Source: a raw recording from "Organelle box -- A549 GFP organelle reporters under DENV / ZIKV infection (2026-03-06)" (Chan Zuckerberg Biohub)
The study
Live A549 human lung adenocarcinoma cells, each well carrying one GFP-tagged organelle marker, were imaged every 6 h in two uninfected wells, one Dengue-virus well and one Zika-virus well. The collection allows organelles and cell appearance to be compared across these conditions.

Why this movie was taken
It is one of 8 Zika fields (well D1) with this marker; 9 Dengue and 18 uninfected fields also exist. It was not chosen for what it shows and may be uneventful. Left: GFP-tagged MAP4, a microtubule marker, as a maximum projection that may not span the cells' whole depth (spinning-disk confocal; gamma 0.7; brightest parts can saturate). Right: label-free phase of the same field, one plane, reconstructed from brightfield. 0.353 µm per pixel. Only 4 frames, at 0, 6, 12 and 18 h after the first; filming began an unspecified few hours after virus was added, dose not given. No channel reports which cells are infected. Cells can move, divide or detach unseen between frames. No correction for bleaching, drift or focus was added. Fields of one well may overlap and are not independent replicates.

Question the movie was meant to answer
In a well given Zika virus, do the MAP4-GFP pattern, cell shape or cell number change over 18 h, and if so how?

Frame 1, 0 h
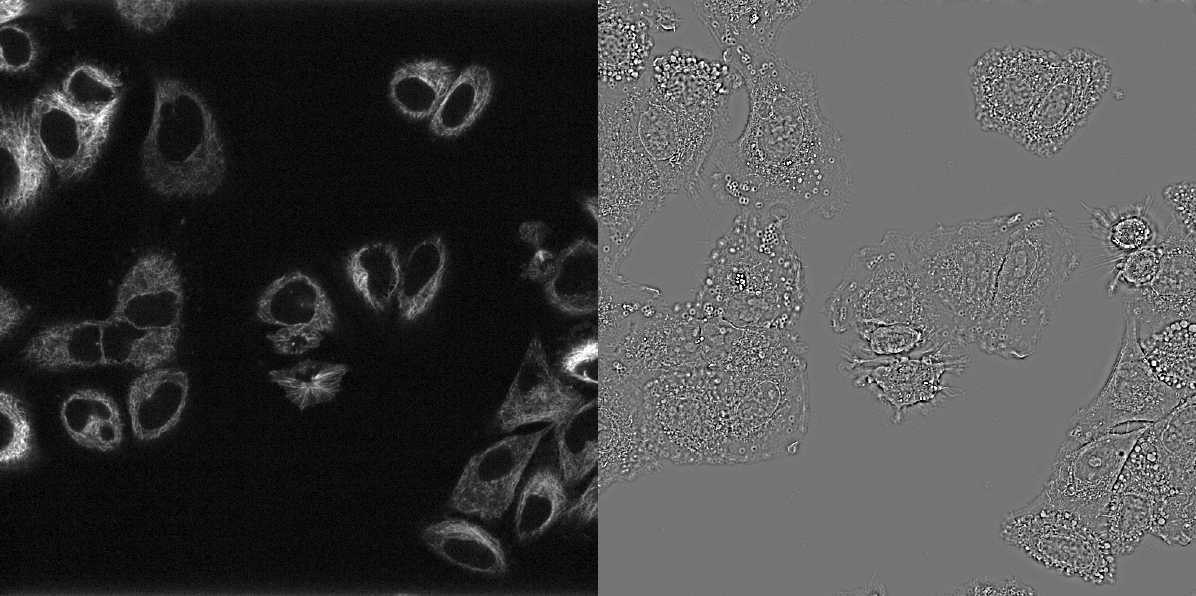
These A549 cells are lung epithelial cells whose microtubules carry vesicles, position organelles and build the mitotic spindle. MAP4 binds along microtubules and stabilises them, so MAP4-GFP reports where the MAP4-decorated network lies. Zika virus replicates on ER membranes, and in other work flaviviruses rearrange the ER and draw the cytoskeleton around their replication sites, with cell death usually coming later. The experiment asks whether such remodelling or loss of cells appears here over 18 h.

At this point most cells look like spread, adherent interphase cells in loose islands with open substrate between them. MAP4-labelled filaments wrap around nuclei that exclude the marker, and in several cells the signal is densest near the nucleus while phase shows thin cytoplasm extending well beyond it. Expression differs between cells, so brightness alone says little about infection. Two small adjoining cells near the centre, one with filaments fanning from a focus and spiky edges in phase, are probably daughters respreading after division. The rounded pair with retraction fibres at the right may also be dividing, although detachment or stress could look similar. Many cells contain granules or vacuoles, but without an infection marker or a pre-virus frame, none of this can be attributed to Zika.

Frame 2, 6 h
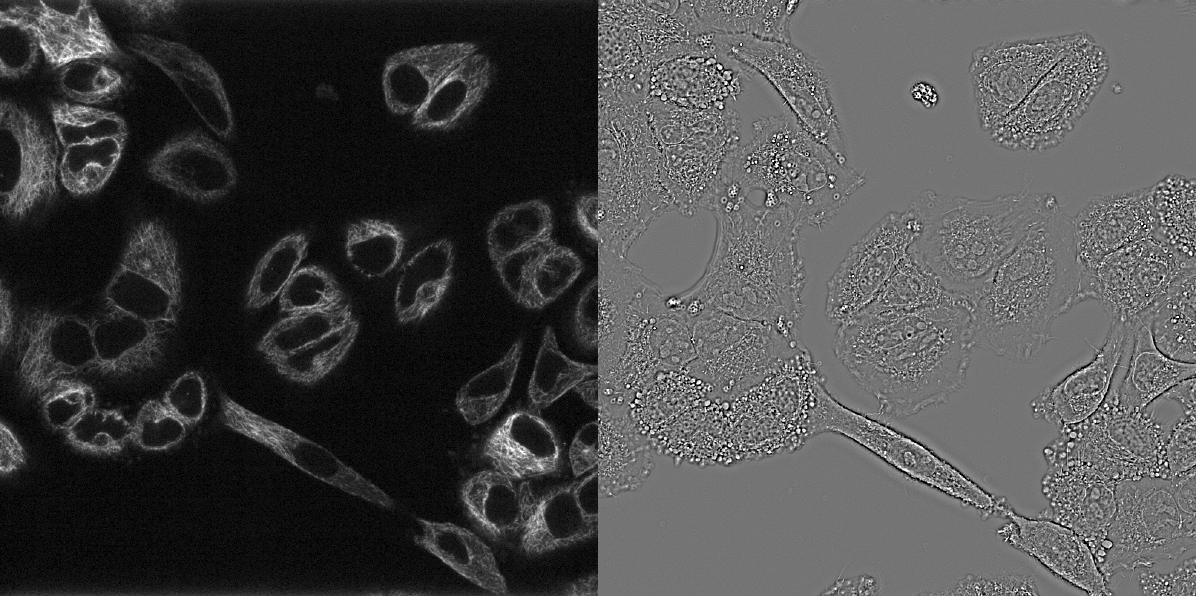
The population is still dividing and moving, with no clear cell loss: nuclear areas outlined by MAP4 rise from roughly 28 to 38, though some cells may have entered from the edges. The two small central cells have flattened into a larger spread area where filaments surround two adjoining nuclei, supporting the earlier reading of daughters respreading after division. The single cell next to them has also given way to two, so three nuclei became four and the exact lineage is uncertain. The rounded pair at the right has been replaced by flat, granular cells with full MAP4 networks, so division probably fits better than detachment. The dim cell at upper left has been replaced by two similarly dim ones, possibly its daughters. At the lower rim of the left island, four nuclear areas lie where two did, in cells now crowded with refractile vesicles.

A spindle-shaped cell stretches across open substrate from that island, its MAP4-labelled filaments aligned along its axis as in a migrating cell, although its origin went unseen. One vesicular clump on bare substrate, nearly lacking MAP4 signal, is probably a dead-cell fragment. Filaments remain well formed. Microtubules indenting or crossing several nuclear areas suggest lobed or overlapping nuclei, but similar profiles existed at 0 h and occur in uninfected fields, so nothing here points specifically to Zika.

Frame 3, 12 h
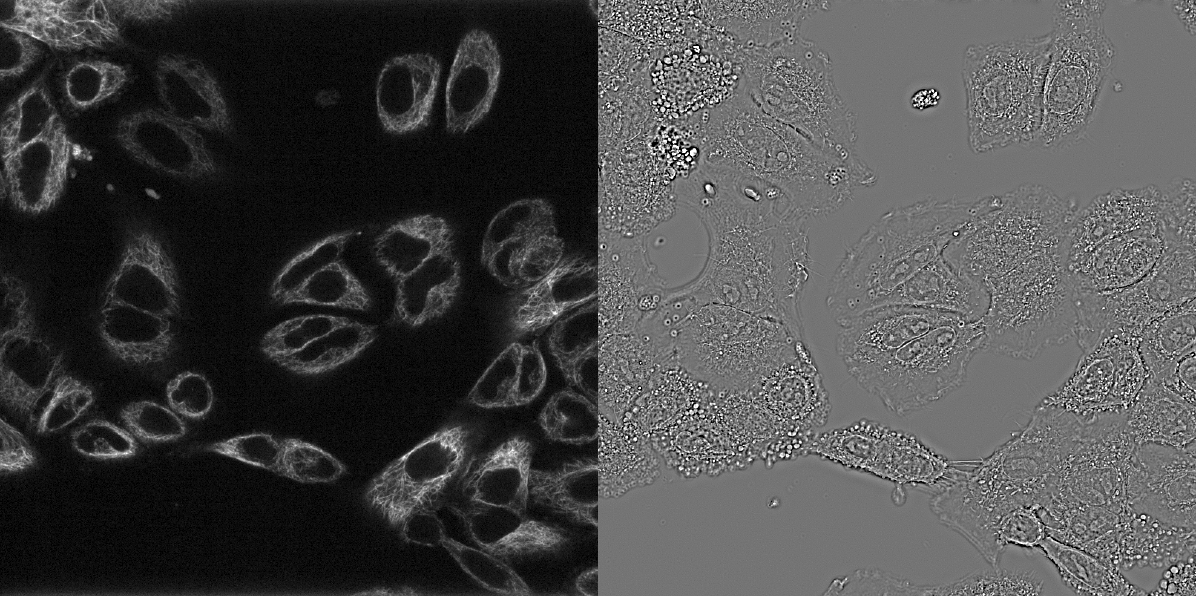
The cells go on spreading and moving with intact microtubules, and the gain in number has slowed (roughly 40 nuclear areas against 38), but one cell in the upper-left island has probably died. Where a lobed MAP4-positive cell lay at 6 h, phase now shows a dense vesicular cluster, with compact, structureless MAP4-positive fragments and refractile bodies nearby, as apoptotic breakup would leave. Which cell died is unclear: the network just to the left encloses two nuclear areas, as the lobed cell did, so that cell may have shifted and a neighbour been lost. Zika could cause such a death, but so could background turnover. The vacuole-laden cell just above keeps a filamentous network around its nucleus.

The spindle-shaped cell has given way to a shorter body with two adjoining nuclear areas, tethered to the right island by thin fibres; division fits, but a second cell arriving is possible. Below that island's strongly labelled cell, which has spread filaments toward open substrate, a small rounded cell joins an elongated one through a narrow neck, perhaps late daughters or merely overlapping neighbours. In the central island, one nuclear area now curves around a dense MAP4 patch; indented nuclei beside dense microtubules also occur in uninfected fields. The upper-right pair's networks have separated while phase shows the cells still touching. There is no population-wide collapse of the microtubule network.

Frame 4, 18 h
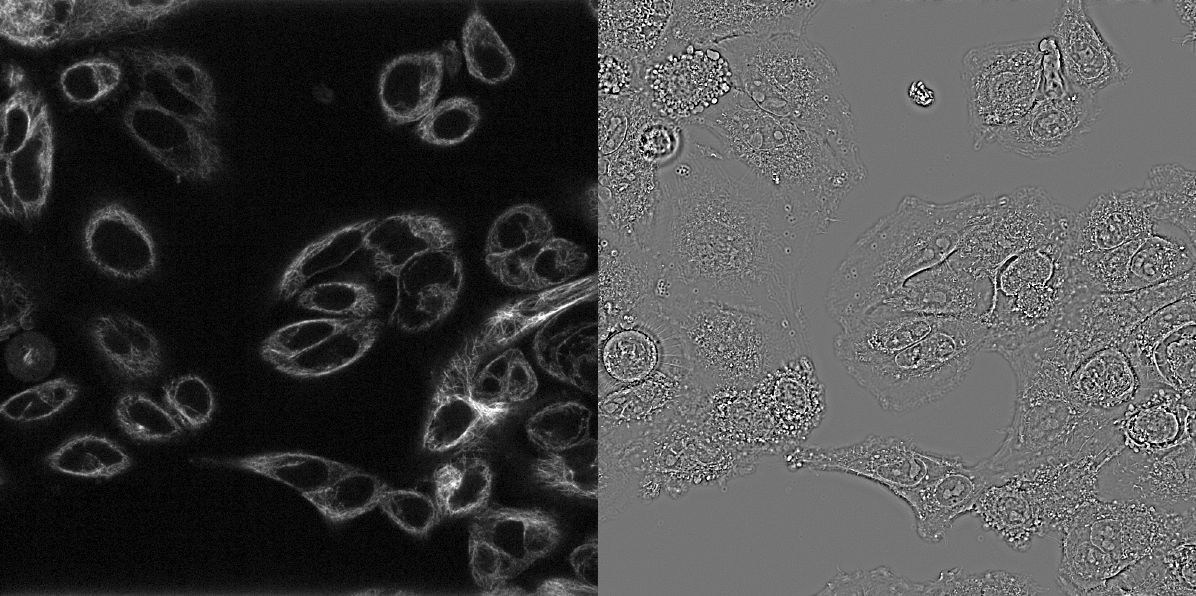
The population remains viable enough to divide and close gaps, with about 39 nuclear areas against 40 at 12 h, and its microtubules show no general collapse. At the left edge, one cell has rounded up with retraction fibres; its MAP4 is mostly diffuse around a small central focus, as expected when interphase microtubules give way to a mitotic spindle, although the spindle is not clearly resolved. The upper-right pair has become three cells, so one probably divided, but the refractile, weakly MAP4-positive body between them could be a shrunken cell. In the left island, two adjoining nuclear areas have separated and cells have spread across the former opening. The suspected dying cell's cluster is now a compact round body with almost no MAP4 signal, which strengthens the death reading.

Several cells now hold looser, coiled networks. In the central island, the nuclear area that curved around a MAP4 patch at 12 h has become a rounded MAP4-poor area beside a whorl, and phase shows a sharply rimmed rounded body roughly 20 µm across with a granular one below it. In the right island, filaments form nested arcs at the field edge and a loose ring around another sharply rimmed body. In other work on Zika-infected A549 cells, clustered replication vesicles and the nucleus become enclosed by a microtubule cage (PMC13288479), so virus-induced remodelling is possible; cell overlap, engulfment, a swollen vacuole or a rounded nucleus would also fit. Without an infection readout, Zika cannot be assigned as the cause.

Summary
A549 microtubules organise the cytoplasm between divisions and are rebuilt into a spindle at mitosis; MAP4-GFP follows the MAP4-bearing part of this network. At 0 h most cells were flat, with filaments around marker-free nuclei, while two small central cells and a rounded pair at the right were probably dividing or just divided. By 6 h flat cells with full networks occupied both places, the vesicle-rich lower rim of the left island held four nuclear areas where there had been two, and a spindle-shaped cell spanned open substrate. At 12 h one cell in the upper-left island had probably died, leaving a vesicular cluster and MAP4-positive fragments; by 18 h a compact, nearly MAP4-free body remained. Meanwhile cells closed an opening beside the left island, still there at 12 h. At 18 h a rounded left-edge cell with mostly diffuse MAP4 was probably mitotic, the upper-right pair had become three cells, and several cells held coiled MAP4 networks around sharply rimmed bodies. Most cells kept filamentous networks throughout.

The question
The movie answers this partly. Cell number rises: MAP4-outlined nuclear areas go from roughly 28 at 0 h to 38, 40 and 39, with most of the gain by 6 h, although overlap and movement across the edges make counts approximate. One death is likely. Individual shapes change with spreading, migration and probable division, and the network shows no general collapse. It also broadens little: bright MAP4 signal covers about a third of the cell-covered area at every time (0.32 to 0.37), whereas in three uninfected fields it rose from 0.34-0.37 to 0.48-0.57. Two other Zika fields rose to 0.46 and 0.52, so this is not a uniform effect of the Zika well, and differences in cell density, marker expression or imaging depth could contribute. None of this can be assigned to Zika: infected cells are unmarked, there is no pre-virus frame, and each condition has only one or two wells. Low infection or effects later than 18 h remain possible.

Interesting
1. The two small central cells at 0 h are followed by two adjoining nuclei within what looks like one outline at 6, 12 and 18 h. Failed cytokinesis could leave a binucleate cell, but closely apposed daughters could look alike, and the neighbouring cell's replacement by two makes lineage uncertain. Paired nuclei in one outline also occur in uninfected fields, so this need not involve virus. Confidence is low to moderate. Membrane and DNA labels, imaged every few minutes, would decide.

2. A central-island nuclear area has a small MAP4 patch beside it at 6 h, curves around a larger one at 12 h, and becomes a sharply rimmed rounded area beside a whorl at 18 h; the right island has similar cells at 18 h. In other work Zika's clustered replication vesicles and the nucleus are enclosed by a microtubule cage in A549 cells (PMC13288479). Coiled networks and sharp rims also appear at 18 h in two other Zika fields and looked rarer in three uninfected ones, but indented nuclei are common there. An overlapping or engulfed cell, or a vacuole, remains possible. The pattern is fairly clear, the cause uncertain. Three-dimensional imaging with DNA, membrane and viral-RNA labels would test it.

3. A heavily vacuolated upper-left cell seems to stay attached, with a MAP4 network, for 18 h, so vacuolation need not mean imminent death. Vesicle-rimmed cells occur in uninfected fields as well. Confidence is moderate, since its identity across gaps is inferred. Lipid and lysosome dyes with a death reporter would identify the vesicles and its fate.

